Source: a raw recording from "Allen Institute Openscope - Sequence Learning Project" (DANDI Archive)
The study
Head-fixed mice on a running wheel passively watch three 2 s greyscale natural movie clips (A, B, C) while two-photon microscopy images four visual cortical areas at two depths each. Sessions in random order come before and after training with the fixed sequence A-B-C. The project asks whether cortical neurons come to predict a learned sequence, and whether several areas share this.

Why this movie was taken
One of many recordings, not selected for its content. It samples the random-order block (clips and grey screen) after 500 A-B-C repeats, with no earlier training session on record, 55 min into the session. Awake female mouse 688426, 145 days old, Cux2-CreERT2;Camk2a-tTA;Ai93; primary visual cortex (V1), 165 µm deep. GCaMP6f in upper-layer excitatory neurons brightens when a cell fires. Left: fluorescence, fixed contrast. Right: same field as dF/F against each pixel's median in this clip, 0% black to +51% white; flickering speckle is noise. 142 frames, 0-59.32 s, about 0.42 s apart, each averaging 4 raw frames, so brief events are blunted; motion-corrected by the authors, cropped, shrunk, smoothed. Pixel 1.19 µm. Onsets (s): grey 0.8-6.8; B 6.8, 8.8, 10.8; A 12.8; B 14.8, 16.8; C 18.8; A 20.8; grey 22.8; C 24.9; B 26.9, 28.9; A 30.9; grey 32.9; C 34.9; B 36.9; A 38.9; B 40.9, 42.9, 44.9; grey 46.9; A 48.9, 50.9; C 52.9; A 54.9, 56.9, 58.9. C was already on at 0 s. Wheel speed about 0 throughout.

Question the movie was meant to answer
Does fluorescence change in this field, where and when, and is any change related to the clips or grey screen?

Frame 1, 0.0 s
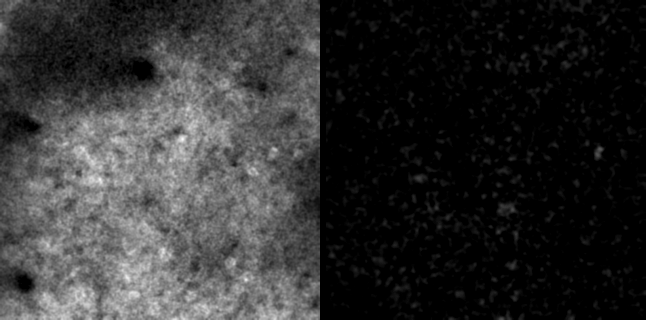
This is layer 2/3 of primary visual cortex in an awake, still mouse. Its excitatory pyramidal neurons carry GCaMP6f: spikes open voltage-gated calcium channels, calcium binds the indicator, and the cell brightens within tens to hundreds of milliseconds, then fades as calcium is pumped out. Cell bodies appear as small bright discs or rings, because the indicator is largely kept out of the nucleus. They sit in a hazy neuropil of labelled dendrites and axons, whose glow pools many processes. Blood vessels carry no indicator, so the round dark holes are probably vessels cut across, and the broad dim region is probably the shadow of a larger vessel nearer the surface.

In other work, layer 2/3 cells fire sparsely and selectively to features of natural scenes, under strong local inhibition. Here the clips come in random order after 500 A-B-C repeats, so the test is whether responses follow the clip itself, its predecessor, or the grey screen.

Clip C is already on, yet the population is quiet. One soma-sized spot, beside a bright cell body, is modestly above its median, and a fainter, broader patch may be neuropil or noise. A single frame cannot tie either to C.

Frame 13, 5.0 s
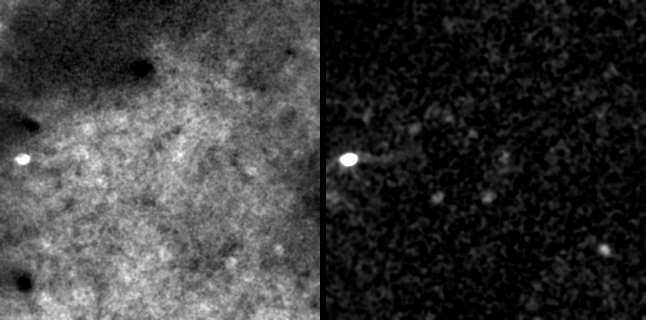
Individual layer 2/3 neurons are firing in turn while the screen is grey, so the network stays active without a clip. A cell beside the vessel at the field's edge brightens around the switch from C to grey at 0.8 s and is dark by 1.7 s; it could reflect the end of C, its offset, or chance.

A neighbour across that vessel is bright at 1.7 s, fades through 4.2 s as calcium is cleared, then fires again, more strongly, by 5.0 s. A thin process running away from its soma lights up too, probably a dendrite lying in the imaging plane, where back-propagating spikes of a burst could open calcium channels.

Other cells brighten separately at 1.7, 2.5 and 4.2 s, and a few more weakly at 5.0 s, along with a slight, diffuse rise in the surrounding neuropil. These scattered times suggest ongoing internal activity more than one shared response to grey onset, but a single grey period cannot settle that.

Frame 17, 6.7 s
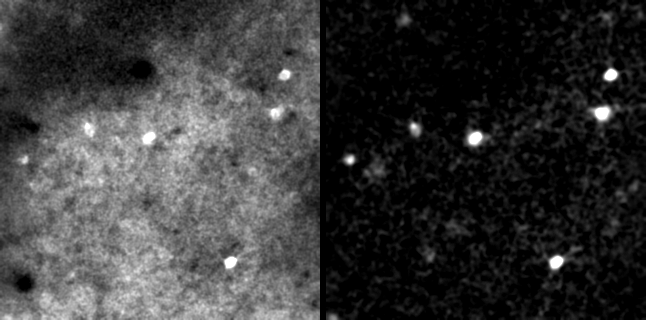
Firing shifts from one cell at a time to several together, just as grey gives way to clip B at 6.8 s. The neuron beside the vessel stays bright through 6.3 s and is clearing its calcium by 6.7 s, so its burst probably continued past 5.0 s. A second neuron, nearer the middle of the field, switches on by 5.5 s, stays elevated during grey and strengthens at 6.7 s. Another, deeper in the field, brightens only briefly around 6.3 s.

At 6.7 s three more somata light up at once, far apart, and one shows a short process, probably a proximal dendrite. A fourth brightens sharply, having already begun rising at 6.3 s, before B. Shared visual drive is a plausible cause, because the averaged frame may include the first moments of B. That cell's early start and the uncertain timing leave a spontaneous population event equally possible. The repeats of B at 8.8 and 10.8 s will test whether these same cells return.

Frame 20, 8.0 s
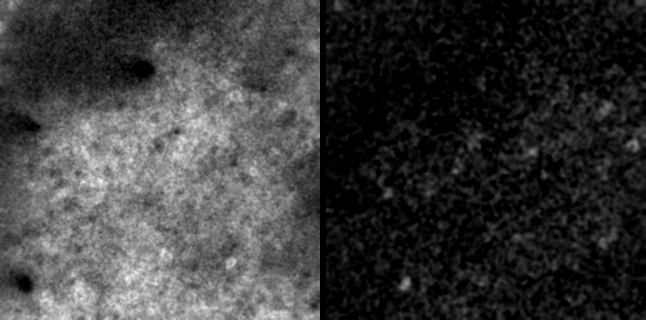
The co-active group falls silent as clip B plays: its neurons stop their bursts and clear the calcium, and nothing comparable replaces them. The cell low in the field drops steeply by 7.2 s and is near its median by 7.6 s. The pair near the side edge fades more slowly, and the more central neuron still has a faint trace at 7.6 s, with a short process, probably a proximal dendrite, visible at 7.2 s. Slower fading could mean a larger calcium load or a few extra spikes.

One neighbour of the central cell joins only at 7.2 s, weakly, and another patch brightens briefly elsewhere. By 8.0 s only faint spots and a slight, diffuse neuropil rise remain, close to noise.

So the first second or so of B does not sustain this group. A brief response to B's onset, or a spontaneous event that merely coincided with it, would both fit; sparse firing under strong inhibition could explain the quiet that follows.

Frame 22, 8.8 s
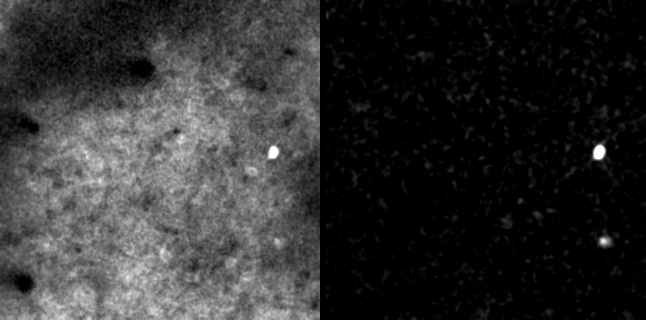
Two neurons on the same side of the field now dominate, one after the other, while the rest of the population stays quiet. The lower cell, only faint at 8.0 s, fires by 8.4 s, before B repeats at 8.8 s, and is already weaker at 8.8 s. A third soma between them brightens modestly at 8.4 s and is dark one frame later.

The upper neuron then goes from near its median to saturating brightness within one frame, with its whole soma filled. A dense burst, with calcium entering much faster than it is pumped out, would explain this. However, neuropil dims across the field and the cells in view change slightly, so a small axial shift of the brain may have brought a bright cell into focus.

The group seen at 6.7 s does not return at this first moment of repeated B. The next frames will show whether it is only late, and whether the bright neuron decays like a calcium transient.

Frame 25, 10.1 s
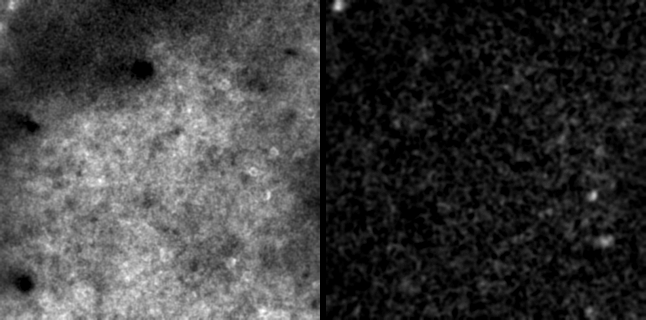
The neuron that burst at 8.8 s is now clearing its calcium, so the brightening looks more like firing than a new cell drifting into focus. Its soma is still bright at 9.3 s and faint from 9.7 s, and by 10.1 s a ring with a dark nucleus shows at the same spot. Because the peak is clipped and neuropil recovers across the field as the cell fades, a small focus shift could still have exaggerated both its rise and its fall.

Meanwhile three other cells from the end of the first B stir again. The soma between the upper and lower cells, which flickered at 8.4 s, fires at 9.3 s, fades, then brightens at 10.1 s. The lower cell declines to 9.7 s and edges up at 10.1 s, so it may be starting new spikes. A cell at the far corner, also lit at 8.4 s, returns at 10.1 s.

The group from 6.7 s has not returned more than a second into repeated B, which weakens the case that B's onset drove it. Some cells of 8.4 s are returning at a similar point, 1.3 s into B against 1.6 s before. One repeat could be chance, but it hints that later scenes of B matter more than its onset.

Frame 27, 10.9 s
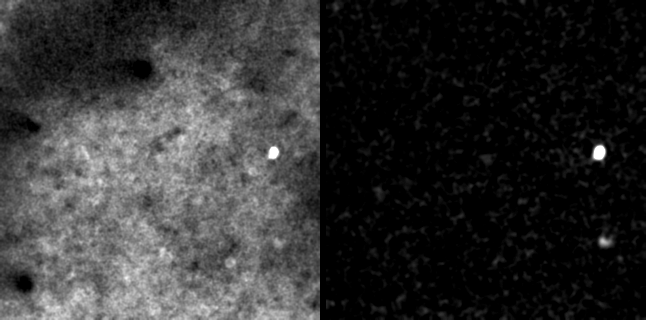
Two neurons now repeat, in the same order, what they did one clip earlier, which strengthens the hint of activity tied to clip B. The lower cell surges at 10.5 s, 1.7 s into B, and is clearing its calcium by 10.9 s; the upper one, the cell that saturated at 8.8 s, begins at 10.5 s and saturates at 10.9 s. Their earlier peaks came about 2.1 s before, also as B was ending.

The upper cell showed no such burst at the first B onset, so its input may be late scenes in B, although an onset response to repeated B or chance still fits. The corner cell, already lit at 10.1 s, stays active at 10.5 s, in the same late-B window as at 8.4 s.

Neuropil dims again and neighbouring rings fade, so a focus shift may exaggerate the upper cell's peak, but the cell was already rising before that. A central neuron fires only at 10.5 s. The end of this B, at 12.8 s, is the next test.

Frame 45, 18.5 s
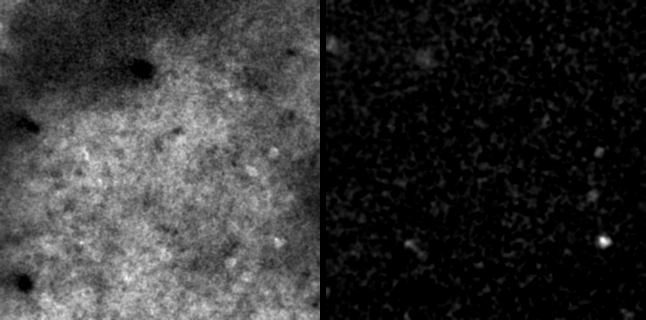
The closing scenes of clip B recruit the same few neurons each time, the clearest clip-locked activity so far. The lower cell fires at 12.6 s (1.8 s into B), weakly at 16.4 s (1.6 s in) and again at 18.5 s (1.7 s in), and is near its median through most of A and early B. The upper cell is saturated by 12.6-13.0 s and at 16.8 s, so it has peaked about 2 s after the onset of all four Bs it could follow. What preceded those Bs differed (grey, B, B, A), as did what followed (B, B, A, B), so B's own late images are the likeliest drive. The soma between them fires at 11.4-12.2 s and weakly at 18.5 s; the corner cell at 12.2-12.6 s.

Clip A recruits a different, brief group. A central neuron peaks at 13.0 s, a soma beside the small central vessel is bright at 13.5-13.9 s, and by 13.9 s another central soma and one at the lower edge saturate. Most have cleared by 14.7 s, the lower-edge cell more slowly. One A cannot show that they are tuned to it.

Another neuron glows 0.9 s into B at 17.7 s and more at 18.1 s. This is evidence for image tuning, none yet for prediction.

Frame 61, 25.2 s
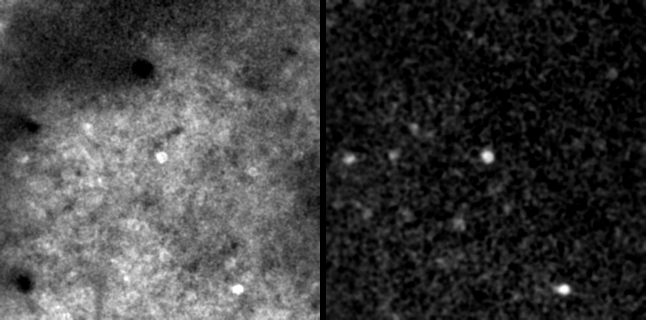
The upper neuron fires once more after a B, and activity then passes through sparse single cells in C and A to a burst in grey. The upper cell saturates at 18.9 s, 2.1 s after B's onset although C has replaced it, so it has now followed all five Bs. In C, a central neuron saturates at 19.8-20.2 s. A neuron touching the lower late-B cell, about 10 µm away, fires at 20.2-20.6 s; it was also active in the first grey, so the late-B cell itself stays silent in C.

A brings little. The central-vessel soma is silent and the lower-edge cell only faint at 21.9 s. At 21.5 s a thin branching process roughly 100 µm long lights up without a bright soma, probably a dendrite of a cell outside the plane. One neuron saturates at 22.3 s, before grey.

The neuron beside the edge vessel is dark at 22.7 s and saturated with a process lit at 23.1 s, 0.3 s after grey onset. It stays bright to 24.4 s and is still elevated at 25.2 s as C begins. This is the cell that burst in the first grey, and it has fired in no clip. Release from inhibition or an OFF response would fit, but two grey stretches cannot exclude chance. By 24.0 s two more somata from the first grey join, with the central neuron that fired in C, so not all are grey-specific.

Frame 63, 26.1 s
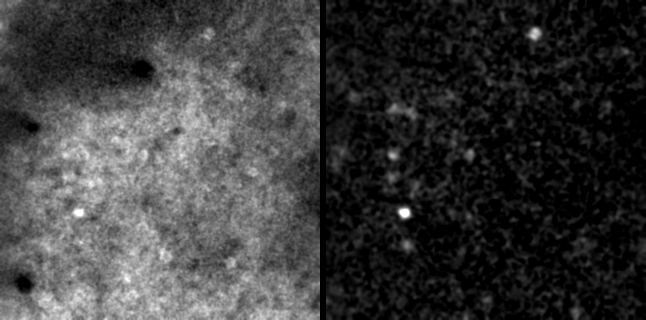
Early clip C brings a quick succession of single neurons rather than one shared response. The two cells that dominated just after C's onset stop firing. By 25.7 s the central one is back near its median and the other is almost there. Clearance this fast suggests brief bursts with little calcium to remove, though a slight focus shift could have sharpened the drop.

At 25.7 s another neuron fires inside a diffuse glow, perhaps its own processes or nearby active neuropil, and it is fading by 26.1 s. A cell below it is only faint at 25.7 s, then saturates at 26.1 s, so its main burst comes about 1 s into C. A distant soma beside the broad vessel shadow joins at 26.1 s, while others flicker weakly.

These staggered times would fit cells tuned to successive scenes in C, or ongoing sparse firing. The C at 34.9 s can test that by showing whether the same neurons return in this order.

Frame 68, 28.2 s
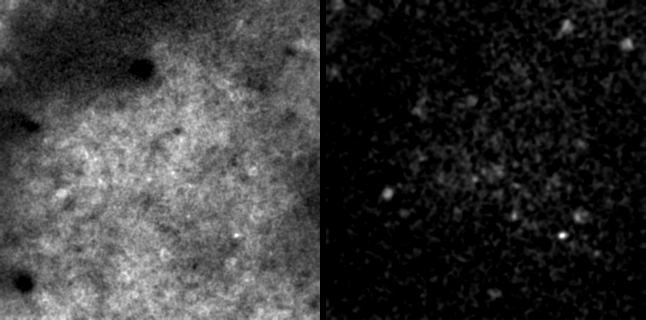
One neuron fires a prolonged burst through the second half of clip C, then falls silent early in B. The cell that saturated at 26.1 s stays clipped through 27.3 s, drops by 27.8 s and is near its median at 28.2 s. GCaMP6f usually fades within a few hundred milliseconds, so the cell probably kept spiking through late C rather than decaying from one brief burst, although clipping hides its true peak. It began well before B, so B cannot have started it; loss of its drive when C ended at 26.9 s would fit.

A close neighbour, at most faint at 27.3 s, saturates at 27.8 s, about 0.9 s into B, and is already fading at 28.2 s, so its burst was much shorter. Scattered somata flicker at 26.5-27.3 s without a shared B-onset response. At 28.2 s a spot smaller than a soma lights up, possibly a dendrite or the edge of a cell. The late-B window, about 1.6 s in, is still to come.

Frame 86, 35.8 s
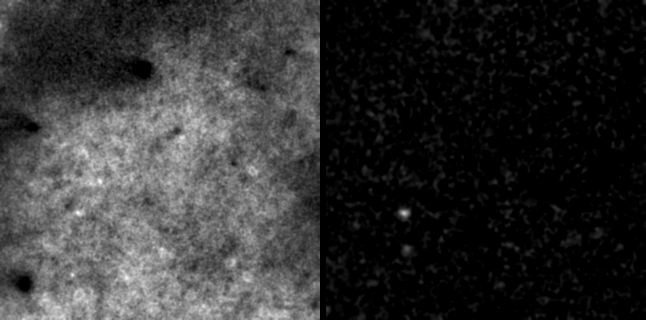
The two neurons that followed every earlier B stay silent through both repeats here, and other cells now mark the clip. The upper and lower cells remain at their medians 1.5-2.3 s into the Bs of 26.9 and 28.9 s, although their somata are still in the plane, so lost drive or reduced excitability is likelier than loss of focus. A central neuron fires at 28.6 s, 1.7 s into B, and more weakly at 30.3-30.7 s, 1.4-1.8 s into the next. The cell that burst at 27.8 s saturates again at 29.9 s, 1.0 s into B, close to its earlier timing. Adaptation, arousal or a change of gaze could swap which cells respond; none was recorded here.

One neuron near the side edge saturates at 32.0 s, 1.1 s into A, and has nearly cleared by 32.8 s. It sits about 70 µm from the upper cell, so it is not that neuron. The central-vessel soma is silent in this A.

The grey candidate is silent throughout this grey, so its response is not reliable. At 35.3-35.8 s, 0.4-0.9 s into C, the neuron that burst through the previous C fires modestly, earlier in the clip and more weakly than before.

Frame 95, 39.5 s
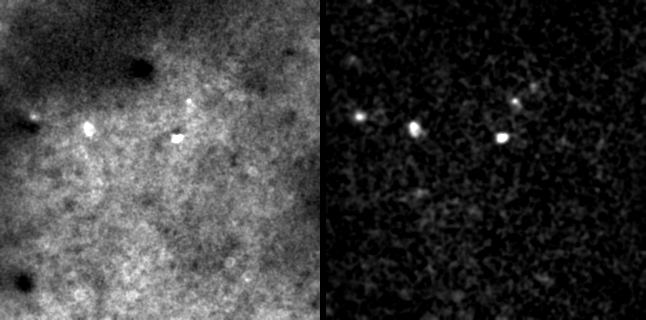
Several neurons fire together early in clip A, after a sparse succession of single cells through late C and B. The C test fails: the neuron active at 35.8 s has almost cleared its calcium by 36.2 s, and no prolonged burst like the one at 26.1-27.3 s appears, so that burst was not a reliable response to C.

During B, one soma glows just after onset at 37.0 s. The soma active at 37.9 s, 1.0 s in, is the one that fired at 27.8 and 29.9 s, so it has now responded at nearly the same point in three successive Bs. At 38.7 s the central late-B neuron and one below the broad vessel shadow return only weakly, and the upper and lower cells are silent.

By 39.5 s, 0.6 s into A, two well-separated somata saturate and two others are bright. One saturated cell, beside the small central vessel, and the bright soma nearest it also fired at 13.5 s in an earlier A, although the vessel cell was silent in the two As between. Shared drive from early A could recruit them unreliably. The other saturated cell fired in both active grey stretches, so it is not A-specific. The cell on the edge vessel's rim was active from 37.9 s, so A did not start its firing; it is not the earlier grey candidate. The A at 48.9 s, which follows grey, can help test this.

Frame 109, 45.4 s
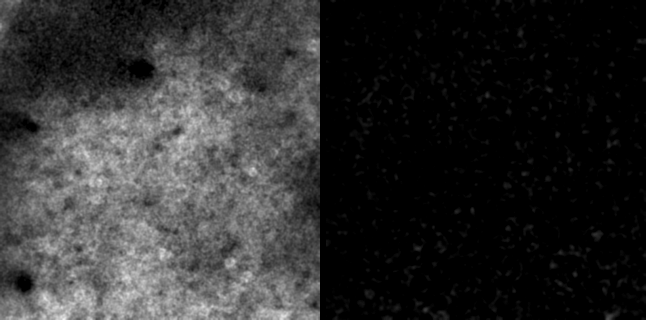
Clip B still recruits neurons at repeatable moments, but not the cells that marked it earlier. Near 1.6-1.7 s into B, a soma near the side edge above a vessel fires at 42.5 s and again at 44.6 s. It lies on the opposite side of the field from the earlier lower cell, so it is a different neuron; the lower and upper cells stay silent through both Bs. At 44.6 s the soma below the broad vessel shadow fires clearly and the central late-B neuron weakly, each having been faint around 42.5-42.9 s. Both had glowed at 38.7 s, so a second set of late-B cells is emerging.

The neuron that fired 1.0 s into the last three Bs skips the B of 40.9 s and returns at 43.8 s, 0.9 s into the next, so its response is selective but unreliable. Sparse drive that only sometimes reaches threshold would fit.

The early-A group is fading at 40.0 s and cleared by 40.4 s, so its firing did not last through A. A cell at the lower edge saturates alone at 44.2 s. By 45.4 s, early in the third B, the population is quiet. The end of this B is the next test.

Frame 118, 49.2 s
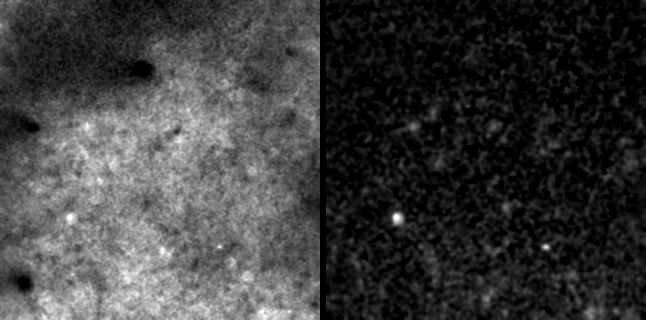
One central neuron fires a strong burst during grey, after late B has again recruited part of its newer set. The central late-B neuron rises from a faint patch at 46.3 s to a modest peak at 46.7 s, 1.8 s into B, and the soma below the broad vessel shadow brightens with it; both have almost cleared by 47.1 s. The central cell has now signalled, strongly or weakly, late in each of the last six Bs. The edge cell of the last two Bs stays dark, so its response is unreliable.

At 48.0 s, 1.1 s into grey, another central neuron saturates and a lower neuron fires too. It is the cell that burst 1.2 s into the grey of 22.8 s, and also in C at 19.8 s, but not in the grey of 32.9 s, so it is neither grey-specific nor reliable. It fades through 49.2 s, so A is not driving it. The edge-vessel grey candidate stays dark for a second grey stretch running.

By 49.2 s, 0.3 s into A, a different soma is bright and diffuse neuropil signal rises, perhaps early visual drive, though refocusing is possible. A spot about 8 µm across, smaller than a soma, lights where one did in the As at 14.3 and 21.9 s, probably a dendrite with A-related input.

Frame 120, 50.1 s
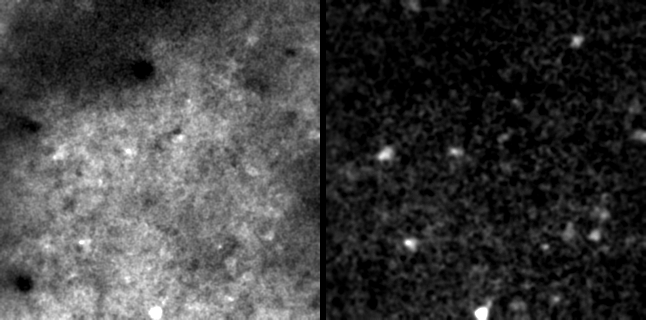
Early clip A recruits several neurons in rapid succession, some of them seen in earlier As. By 49.6 s, 0.7 s into A, the soma beside the small central vessel saturates, as it did at 39.5 s and at 13.5-13.9 s, 0.6-1.1 s into two other As. Those followed B and this one follows grey, so the B-to-A change is not required. The same cell was silent in the As of 20.8 and 30.9 s, so it responds on three of five. The soma nearest it and its saturating partner across the field also return from 39.5 s, although that partner fires in grey too.

The response is brief. The soma bright at 49.2 s is dark by 49.6 s, and the central-vessel cell and its partner have largely cleared their calcium by 50.1 s. Other somata, widely scattered, then brighten about 1.1 s into A. Near the lower edge, activity passes between two touching neurons; the second, saturated at 50.1 s, is the cell that fired 1.1 s into A at 13.9 s. The small bright spot peaks at 49.6 s without an obvious soma.

Successive scenes driving different cells would be image tuning, not evidence of prediction. The A at 50.9 s tests this almost immediately.

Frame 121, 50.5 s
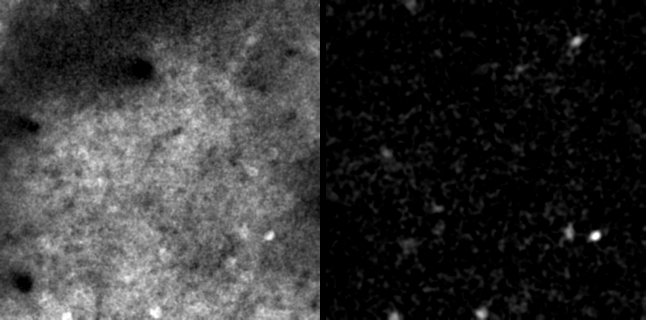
Activity passes from the early-A group to a smaller set of neurons as clip A reaches 1.6 s. Three somata in the central field that fired at 50.1 s fall to or near their medians within one frame, which suggests short bursts with little calcium left to clear. The cell at the lower edge is coming down from saturation more gradually, as expected after a larger calcium load.

Against this decline, one neuron toward the side edge goes from modest to saturating, so it is probably bursting now. Its close neighbour keeps a weaker glow, a distant cell holds its level, and another soma lights up at the lower edge. Neuropil dims across the field, so a slight focus shift may have sharpened the losses, but it would not easily explain these selective gains.

The staggered firing fits cells tuned to successive scenes in A, or ongoing sparse activity. The repeat at 50.9 s should bring the bursting cell back near 52.5 s if late A drives it.

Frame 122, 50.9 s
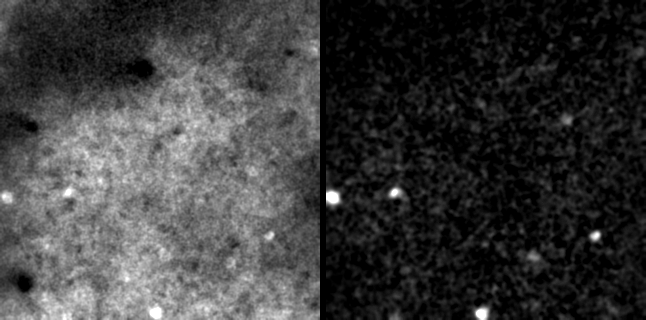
Firing passes to a new set of neurons as the first A ends and its repeat begins. Two somata on the same side of the field, neither evident at 50.5 s, saturate within one frame, which suggests dense bursts. One of the two lower-edge cells already active at 50.5 s also climbs to saturation, so it is probably still spiking, while the other has nearly cleared its calcium.

The late-A neuron toward the side edge is now dimming, and its neighbour and the distant cell have returned to near their medians, so those bursts were short. Diffuse neuropil signal recovers across the field, so a small focus change may exaggerate some of these changes, though it would not readily fill just two somata.

This frame barely reaches the repeat's onset at 50.9 s, leaving little time for visual signals to arrive. The closing scenes of A, or spontaneous firing, are therefore likelier drivers than the repeat. If closing scenes drive the new pair, they should return near 52.9 s.

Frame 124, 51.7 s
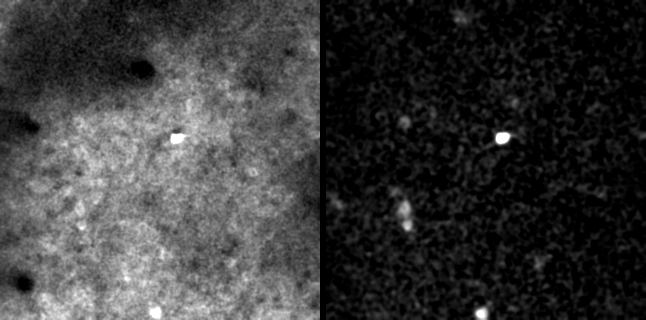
The neuron beside the small central vessel fires early in clip A again, making it the strongest clip-related candidate for A. It is modest at 51.3 s and saturates at 51.7 s, 0.8 s into the repeat, as the same cell did at 13.5, 39.5 and 49.6 s. Those presentations followed B and grey, and this one follows A, so drive from a scene in A explains the match better than a particular predecessor. The cell is selective more than reliable, having been silent in the As of 20.8 and 30.9 s. A faint line leaving the soma is probably a dendrite carrying calcium from the burst. Most of the wider early-A group does not clearly return, although the soma nearest it glows weakly.

Meanwhile the end-of-A pair clears its calcium within two frames. Beside one of them, a neighbour peaks at 51.3 s, then a cell just below it brightens at 51.7 s. The lower-edge cell dims and recovers, probably with fresh spikes; it was also active about 1.1 s into earlier As. The A at 54.9 s, following C, should recruit the vessel cell near 55.6 s.

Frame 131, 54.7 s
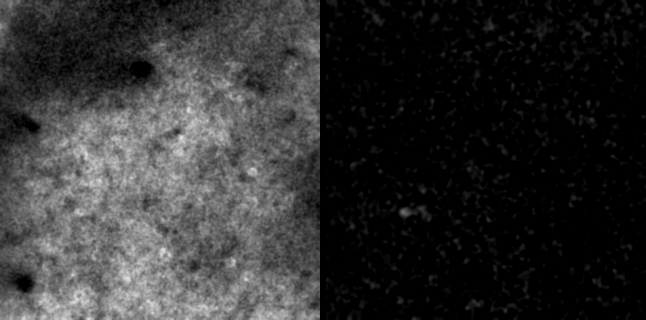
The network goes from late clip A activity to near silence in clip C. The neuron beside the small central vessel is dimming at 52.2 s and has nearly cleared its calcium by 52.6 s, so its burst was short and tied to early A. The late-A neuron does not return near 52.5 s, weakening that link.

The lower-edge cell and one across the field both dip at 52.6 s and recover at 53.0 s. Neuropil dips and recovers with them, so a small focus change is likelier than two synchronized bursts. At 53.0 s, 2.1 s after A's onset, one of the end-of-A pair returns at the edge of the field, modestly, while its partner does not; a different soma fires instead. That is partial support for a response to A's closing scenes.

C then recruits only weak, changing somata. None repeats the prolonged burst of 26.1-27.3 s. The faint soma at 54.7 s is that same neuron, now barely active 1.8 s into C, further evidence against a reliable C response. Neuropil is low, from little shared activity, a focus change, or both.

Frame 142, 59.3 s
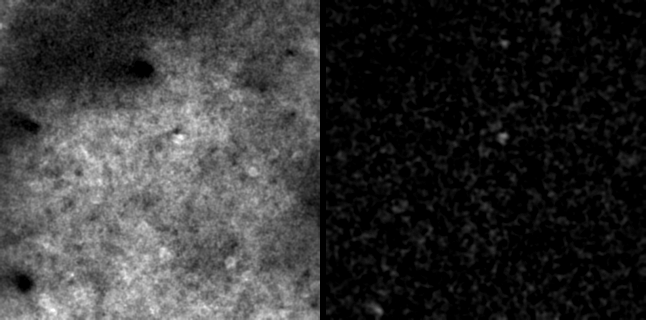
The neuron beside the small central vessel again fires a strong burst early in clip A, but not on every presentation. It stays at its median throughout the first A here, so the response I predicted near 55.6 s did not occur. In the repeat it goes from dark at 57.2 s to saturated at 57.6 s, 0.7 s in, with a thin process lit, probably a dendrite. It has mostly cleared its calcium by 58.5 s, and a modest signal at 59.3 s, 0.4 s into the third A, could be a new response starting.

The lower-edge cell follows the same pattern, barely above its median at 56.0 s and clearly active at 58.1 s, 1.1-1.2 s into each A. Another soma, active at 52.2 s, is weak at 56.4 and 58.1 s, again in the second half of A.

Overall, the vessel cell fired early in five of eight As and the lower-edge cell near 1.1-1.3 s in most of them, at very different strengths. With the B-locked cells, this fits image tuning with variable reliability, within otherwise sparse firing. No grey response held across all grey periods. Both As that followed C left the vessel cell silent, but so did one that followed B, so nothing here demonstrates sequence prediction.

